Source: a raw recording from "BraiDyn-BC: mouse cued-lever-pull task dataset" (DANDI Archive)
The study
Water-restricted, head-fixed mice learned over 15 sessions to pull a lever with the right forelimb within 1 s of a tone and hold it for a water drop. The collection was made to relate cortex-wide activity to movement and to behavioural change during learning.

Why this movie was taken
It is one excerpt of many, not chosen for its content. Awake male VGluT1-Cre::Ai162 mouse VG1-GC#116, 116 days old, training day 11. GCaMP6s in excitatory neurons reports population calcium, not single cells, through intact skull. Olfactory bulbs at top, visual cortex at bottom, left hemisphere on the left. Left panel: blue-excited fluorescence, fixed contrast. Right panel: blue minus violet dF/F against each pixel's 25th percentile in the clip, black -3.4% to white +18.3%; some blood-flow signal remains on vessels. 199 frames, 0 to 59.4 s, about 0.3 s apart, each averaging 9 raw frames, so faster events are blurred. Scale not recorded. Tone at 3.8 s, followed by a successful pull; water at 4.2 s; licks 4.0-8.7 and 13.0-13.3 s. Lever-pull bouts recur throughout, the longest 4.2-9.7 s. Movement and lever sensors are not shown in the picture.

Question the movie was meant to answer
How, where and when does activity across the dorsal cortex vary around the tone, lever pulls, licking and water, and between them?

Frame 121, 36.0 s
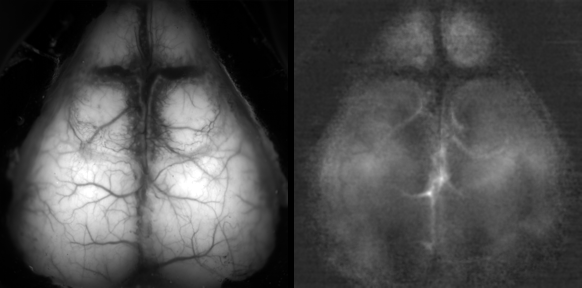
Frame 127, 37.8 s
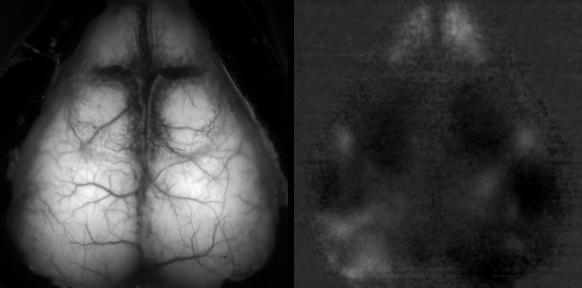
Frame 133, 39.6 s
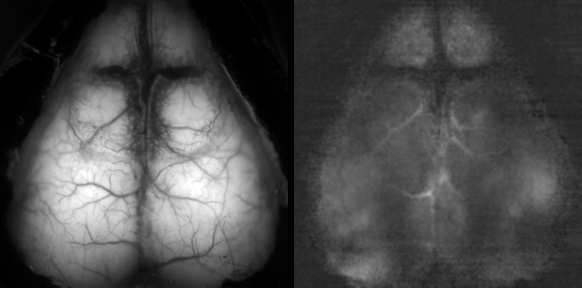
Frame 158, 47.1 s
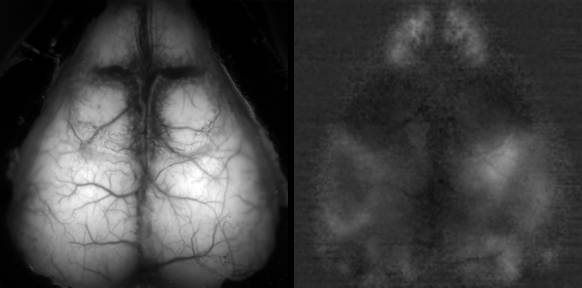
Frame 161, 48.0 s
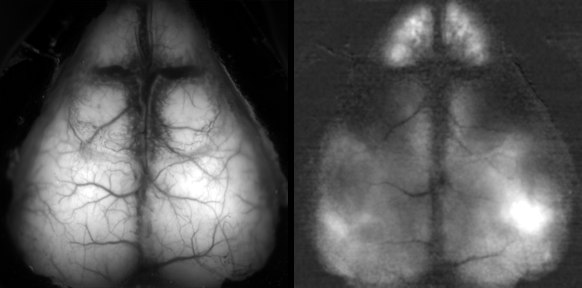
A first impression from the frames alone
Hemisphere-wide left elevation with an abrupt edge at the midline. Frames: at 40.5 s, just after a pull, left calcium is raised from frontal to visual cortex and right up to the sagittal sinus, where it stops at a straight edge. Medial, retrosplenial and posterior left cortex is raised as well as the forelimb focus, and left veins stand out dark. The right is active mainly in its limb patch. Inference: a right-forelimb pull explains a left forelimb focus but not a near-uniform rise of one hemisphere. Lateralised drive, a small roll of the brain or one-sided blood-volume change could produce it.

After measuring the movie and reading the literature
Brief left-heavy cortex burst, strongest of several lopsided moments
For about one and a half to two seconds around the end of one lever pull, much of the middle and back of this mouse's left cortex was more active than the right; the calcium signal is real, and although smaller broad lopsided moments occur in this movie and in four of the five others, none was as strong for its movie, and what caused it was not tested.

What drove this event is untested: there was no body video, no direct violet channel and no full session. The strongest measurement against my reading comes first: scaled to each movie's own activity, this is the most lopsided moment of all six clips, 1.65 SD against at most 1.06 elsewhere.

Cortex here is usually mirror-symmetric: left and right averages correlate at 0.90, retrosplenial cortex at 0.91. Around 40.5 s both sides rise near the end of a pull, but left reaches 6.5% and right 3.2%, and the left decays later. The difference runs through limb/trunk, parietal, visual, retrosplenial and medial motor cortex, 7 of 10 regions tested.

The first description needs trimming. The event lasts about six frames. Lateral frontal cortex, lateral somatosensory cortex and olfactory bulb are not outlying. The straight edge is partly the sinus, with a real step across it. Dark veins occur on both sides in another event.

Artefacts are poor explanations of the peak. Uncorrected blue differs by 3.1%, implied violet by 0.1%, and neither hemisphere moves by more than 0.02 pixel. Violet lags and differs later, adding to the tail. Averaging nine frames blurs timing but cannot create a side difference; rank survives baseline choice, and nothing is clipped. The excerpt is 59 s of a session of 54000 raw frames, so its rarity is unknown, and finding a clip's maximum is expected.

Is it special? Broad one-sided excursions occur 8 times in this clip and in 4 of 5 other movies; one has none. The left map recurs at frame 62 (r = 0.84). But frame 162, right-dominant, is no mirror image (r = -0.40), and medial involvement here exceeds all others. One event cannot separate an extreme tail from a distinct state; I favour the tail at about 60%.

The pull alone does not explain it in this mouse: 15 pulls average 0.05%, and only this one is strongly left-sided. In two other mice asymmetry after pulls is reliably right-heavy, so pull-locking is not absent in general.

Nearest opened work, PMC6510533, finds symmetry dominant near the midline with an asymmetric remainder. What is left as new is a single strong instance reaching midline cortex. The source paper, in the parts read, discusses laterality only under anaesthesia.

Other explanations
Right-forelimb pull drives the left hemisphere. For: follows the 39.7-40.4 s pull. Against: L-R after pulls is null in this mouse's three movies (0.05, -0.04, -0.02). In other mice it is right-heavy: -0.54 (null SD 0.11) and -0.66 (0.20) clearly, -0.36 (0.22) weakly, so asymmetry can be pull-locked there, with the opposite sign. 5%.
Separate lateralised state, not a tail. For: largest of six after scaling, midline cortex involved. Against: a single event, same map weaker at frame 62. About 18%.
One-sided movement, posture, whisking or gaze as driver, in either of the above. About 50%; untested.
Roll or shear. Against: 0.02 px or less. Out-of-plane tilt should change violet with blue; whole-area violet L-R is -0.10. 3%.
One-sided blood volume or correction error. Against: uncorrected blue shows it. It does add to the tail by frames 138-139, when the violet gap (about -0.5) adds to blue (1.75 at frame 138). 5% for the peak. Violet is inferred from the 8-bit panels.
Light or display. Against: three regions have no outlying offset; no clipping; fixed contrast. 1%.
Epileptiform event. Against: 1.5-2 s, structured; published ones are brief, large, nearly always bilateral. No LFP. 3%.

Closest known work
Nearest, opened: PMC6510533. Wide-field voltage and calcium imaging split into (L+R)/2 and (L-R)/2; ongoing activity largely bilateral, more so near the midline, less in monocular V1 and, in task, M2. Same: an asymmetric part on a dominant bilateral one; V1 here least correlated of ten regions (0.50), RSP high (0.91). Differs: statistical, from still periods; the passages read describe no single broad one-sided event including midline cortex. Left as new: one such event, n = 1.
Opened: PMC5604087, epileptiform GCaMP6 events, brief and nearly always bilateral. Opened: PMC12307678 (source), evoked laterality under anaesthesia.
Abstract only: PMC9426778, asymmetric whiskers and gaze in head-fixed mice, a possible driver; PMC5550430, induced seizures following homotopic connectivity.

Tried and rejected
Roll or shear (registration per hemisphere with injected-shift control). Haemodynamics as sole cause at the peak. Illumination, clipping and baseline choice. Average pull-locking in this mouse. Left-specific dark veins. My own earlier claim that similar excursions occur in 5 of 5 other movies: withdrawn to 4 of 5 after scaling. Frame 162 as a mirror image: not supported (r = -0.40). Not run: body video, true violet, full session.

